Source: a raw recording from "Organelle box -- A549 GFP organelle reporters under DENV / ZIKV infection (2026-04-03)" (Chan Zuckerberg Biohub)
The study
Live A549 human lung adenocarcinoma cells, each well carrying one GFP-tagged organelle marker, were imaged in 3D every 6 h on a spinning-disk confocal in two uninfected replicate wells, one Dengue-infected well and one Zika-infected well. The collection allows organelle markers and cell appearance to be compared across these conditions.

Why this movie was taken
It is one uninfected control field, well B1, among 18 control fields (wells A1 and B1) for this marker. Left panel: GFP-tagged LAMP1, a lysosome marker, as a maximum projection that may not span the full cell depth, shown in grey with gamma 0.7; the brightest parts can saturate. Right panel: label-free phase of the same field, one plane. Scale 0.352 µm per pixel. Only 4 frames, at 0, 6, 12 and 18 h after the first frame; filming began a few hours after virus was added to the infected wells. This well received no virus. Contrast is fixed across the listed movies, with no correction for bleaching, drift or focus. Cells can move, divide or detach unseen between frames, and fields of one well may overlap. The field was not chosen for what it shows.

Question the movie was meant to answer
Without infection, do the LAMP1 signal, cell shape and cell number change over 18 h, and if so how?

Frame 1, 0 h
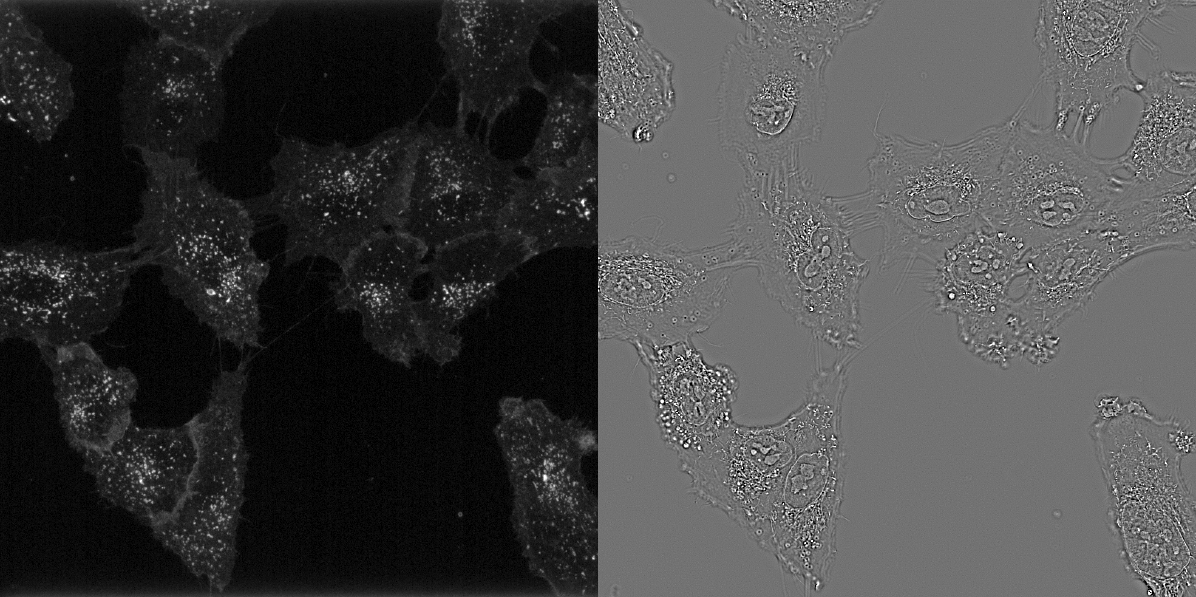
These A549 cells, a lung adenocarcinoma line, sort newly made LAMP1 through the ER and Golgi to late endosomes and lysosomes, the acidic compartments that digest endocytosed and autophagic cargo. LAMP1 is a heavily glycosylated protein of their limiting membrane, and in other cells much of the new protein passes through the plasma membrane on the way (PMC13193097). In other cells, dynein gathers lysosomes near the microtubule-organizing centre and kinesins carry them outward, so their positions reflect transport and nutrient state. This well received no virus, so it tests how far lysosomes, cell shape and cell number drift over 18 h of ordinary culture.

At the start, about sixteen cells, some cut by the field edge, sit in loose islands and cover only half of the substrate. Each holds many separate LAMP1 puncta, densest beside the nucleus and sparser outward, as expected of an active lysosome pool. One central cell has a larger, ring-like LAMP1 body about 3 µm across, probably a swollen endolysosome. Weaker LAMP1 signal outlines cell edges, overlaps and thin processes, consistent with some tagged protein at the surface. Most cells are spread, with clear nuclei and nucleoli in phase, and fine fibres link neighbours. One cell at the end of a three-cell group is drawn in and covered with blebs, with brighter surface LAMP1, while a nucleus with nucleoli still shows inside it; a few others have knobbly margins. This could mean contraction, stress or re-spreading after division. No cell is evidently in mitosis.

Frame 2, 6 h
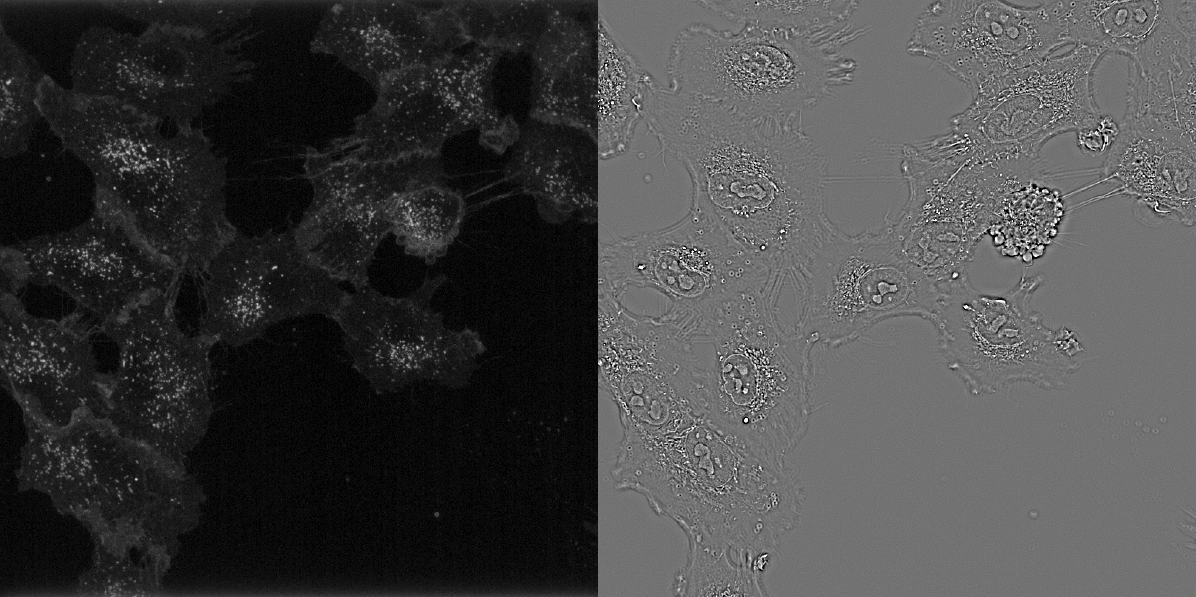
The A549 cells have crawled and re-spread enough to rebuild their islands, while the lysosome pool keeps its basic organization. Particles fixed to the substrate show that the field itself shifted only about 8 µm, so nearly all of this rearrangement is cell movement. The left-hand group now forms a more continuous sheet with small gaps. The cell at the lower right edge has moved out of view, leaving a scatter of small LAMP1-bearing dots within its former footprint and a few fibres at the field edge. These are probably membrane remnants shed from retraction fibres, as migrating cells of other types leave behind (PMC11473597). About eighteen cells are in view and they cover slightly more substrate, a rise too small to separate from traffic across the field edge. Bundles of LAMP1-labelled fibres between neighbours are probably retraction fibres left as margins withdraw.

LAMP1 still marks many separate puncta around nuclei; in one central cell they are gathered on one side, centred about 11 µm from the middle of the nucleus. The brightest puncta stand out about a quarter less than at 0 h while the diffuse signal hardly changes; softer focus or a changed mix of cells in view could contribute. The ring-like body can no longer be identified.

One cell is now rounded and covered in blebs, yet keeps its puncta and surface LAMP1. Cortical contraction probably drives this; early apoptosis or division-related rounding are both possible, and neither is shown.

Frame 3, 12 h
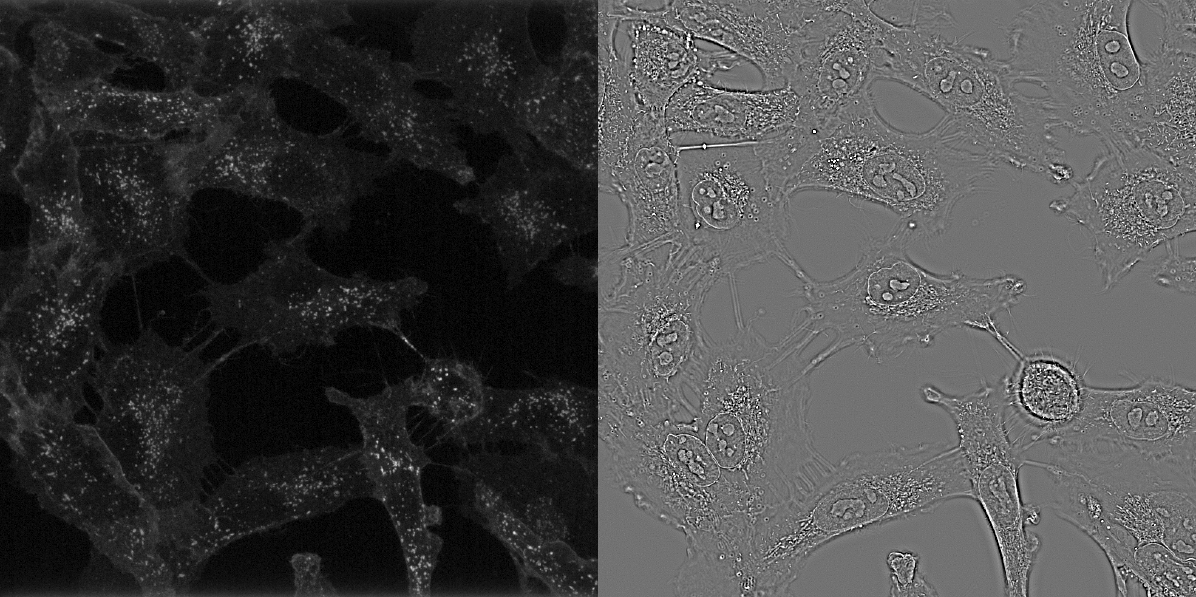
The A549 cells have moved into the large clearing and now cover about 70% of the substrate in view, up from about 55% at 6 h. Roughly twenty-three are visible, against about eighteen, and cover of the lower right quarter has risen from about a fifth to more than half. Many of the new arrivals touch the field edge, so inward migration probably contributes, and unseen division may too; this is not a measured growth rate. The cells form a network enclosing smaller gaps. Some are now narrow and elongated, probably stretched by migration or tension between attachments.

One cell beside the lower-right group is smooth and round, about 20 µm across, with separate LAMP1 puncta inside and thin fibres anchoring it, one of them strongly LAMP1-labelled and reaching the central cell. Mitotic rounding is a good candidate, but no chromosome plate is resolved, and interphase cells losing adhesion also round up and leave retraction fibres (PMC10165398). The blebbing cell from 6 h cannot be identified, so its fate stays open.

Lysosomes remain punctate and mostly juxtanuclear. The central cell is probably the one with the tight cluster at 6 h, because its nucleoli have a matching shape. Its puncta now lie on the other side of the nucleus, centred about 15 µm from it, and extend into a protruding arm. Lysosomes and nucleus have thus changed their relative positions, by organelle transport, nuclear turning or cell movement.

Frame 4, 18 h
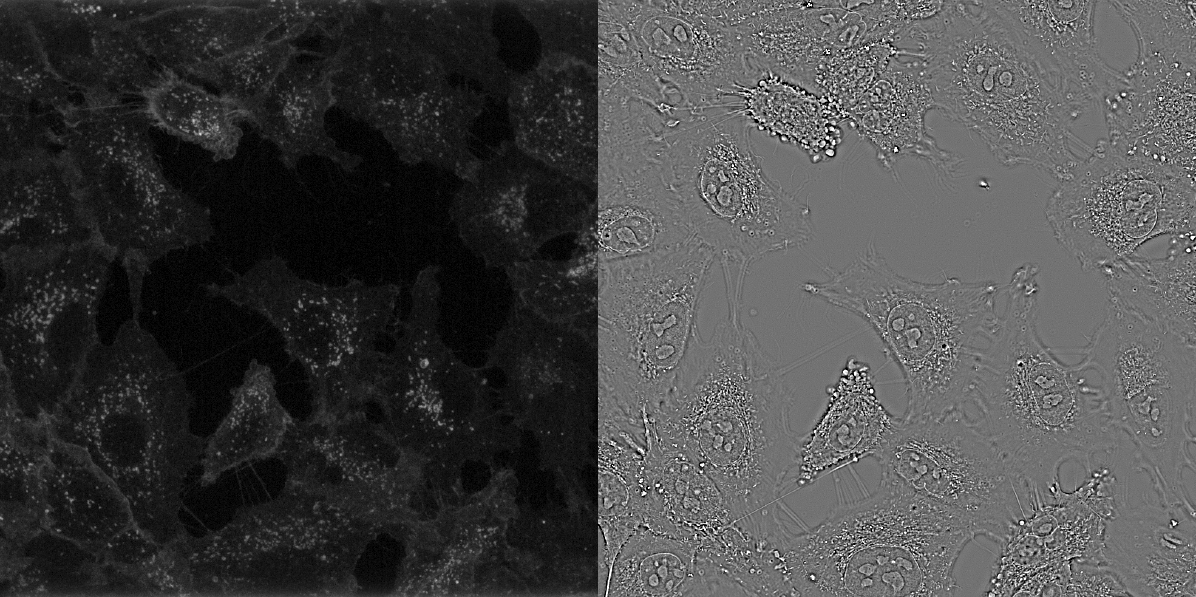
The A549 cells have continued to fill the substrate, now covering nearly 80% of it, even as a wide clearing has opened in the middle of the field. The lower right quarter is now largely covered. Above the central cell, a spread cell has left its place and smaller gaps have merged into a clearing of about 7,000 µm². The central cell has lost its narrow bridges to the groups above and to the left, and a long, thin fibre, probably a retraction fibre, runs toward the lower-left neighbour. At least three cells are now contracted and blebbed, yet keep discrete LAMP1 puncta, and two of these still show nuclei with nucleoli. Their stronger diffuse LAMP1 signal may simply reflect membrane stacked in a thicker cell. Actomyosin contraction is likely, but post-mitotic re-spreading, stress and early apoptosis remain possible.

The smooth round cell is no longer visible. A spread cell with an ordinary nucleus and a ring-like LAMP1 body about 3 µm across lies almost exactly there, so the round cell may have re-spread, but neither this nor division into two daughters can be established. In the central cell, lysosomes now curve around the nucleus, so the outward spread at 12 h was not sustained.

Over 18 h, cells in view rose from about sixteen to about twenty-seven. LAMP1 remained punctate and mostly perinuclear. Its brightest puncta now stand out roughly 40% less than at 0 h while the diffuse signal is only about 10% lower. The puncta also look broader, so softer focus with some bleaching could explain much of this.

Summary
A549 cells deliver LAMP1 to the membrane of late endosomes and lysosomes, which break down endocytosed and autophagic cargo. In other cells, opposing microtubule motors position these organelles, and crawling, adhesion and contraction set cell shape.

At 0 h, about sixteen cells formed loose islands covering half the substrate, each with many LAMP1 puncta densest near the nucleus, plus weaker signal along edges and processes; one cell was contracted and blebbed. By 6 h the islands had been rebuilt, a departed cell had left LAMP1-bearing remnants on the substrate, one cell was rounded and blebbed, and one central cell held a tight juxtanuclear cluster. By 12 h about twenty-three cells had filled much of the large clearing, some elongated, with one smooth round cell among them. In the central cell, puncta lay on the other side of the nucleus and extended toward a protruding arm. At 18 h about twenty-seven cells covered nearly 80% of the substrate although a new clearing had opened in the middle, at least three cells were contracted and blebbed, and the central cell's puncta curved around its nucleus.

The lysosome pool thus stayed punctate and mostly perinuclear while the cells around it reorganized. Six-hour gaps hide the individual histories.

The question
This movie answers the question partly. LAMP1 organization changes little: all four frames show separate, mostly perinuclear puncta. The brightest puncta stand out roughly 40% less at 18 h than at 0 h, while diffuse signal falls only about 10%. Three other uninfected fields, two from the other well, show falls of about a quarter to a third in the puncta, so this is not peculiar to this field. The puncta also look broader; softer focus combined with bleaching could explain much of the change, and less LAMP1 per lysosome is not shown. Cell shape changes but not in one direction: spread cells predominate throughout, with a blebbed cell at 0 and 6 h, elongated and round cells at 12 h, and several contracted cells at 18 h. Cells in view rise from about sixteen to eighteen, twenty-three and twenty-seven, and cover rises from about 50 to nearly 80%. Cover also rises in the other three control fields. Fixed particles show field shifts of only about 8 µm from 0 to 6 h and, from a single particle, 3 µm from 12 to 18 h; the 6 to 12 h shift could not be measured this way. Migration from outside and unseen division could both contribute, and no division was seen here. One field cannot represent all eighteen controls.

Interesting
First, contracted, blebbed cells appear without virus at 0, 6 and 18 h, and in another field of the same well, yet here keep discrete LAMP1 puncta; some still show nuclei with nucleoli. They could be re-spreading after mitosis, when other cells bleb as daughters spread (PMC10778383), contracting under stress or entering apoptosis. One field of the other control well shows a rounded pair joined by a narrow bridge, probably late cytokinesis, so division probably does occur in these cultures. Imaging every few minutes with a chromatin marker and a caspase reporter would separate these, and matters because blebbing alone should not be scored as infection damage.

Second, LAMP1 outlines cell edges and fibres between neighbours, and dots remain where a cell has left. This could reflect surface transit, tagged-protein overexpression or lysosome exocytosis. I am fairly confident of some surface pool, but not of its source. Antibody against the LAMP1 lumenal domain on unpermeabilized cells, compared with untagged A549, would test it.

Third, lysosomes in the central cell went from clustered on one side of the nucleus at 6 h to extended from the other side toward a protrusion at 12 h and curved around the nucleus at 18 h. Matching nucleoli at 6 and 12 h and a similar position at 18 h make one cell likely, though not certain. Transport may follow polarity, or the nucleus may have turned or moved; confidence is low. Frequent imaging with microtubule and nuclear markers, with and without kinesin-1 or dynein inhibition, would test it.

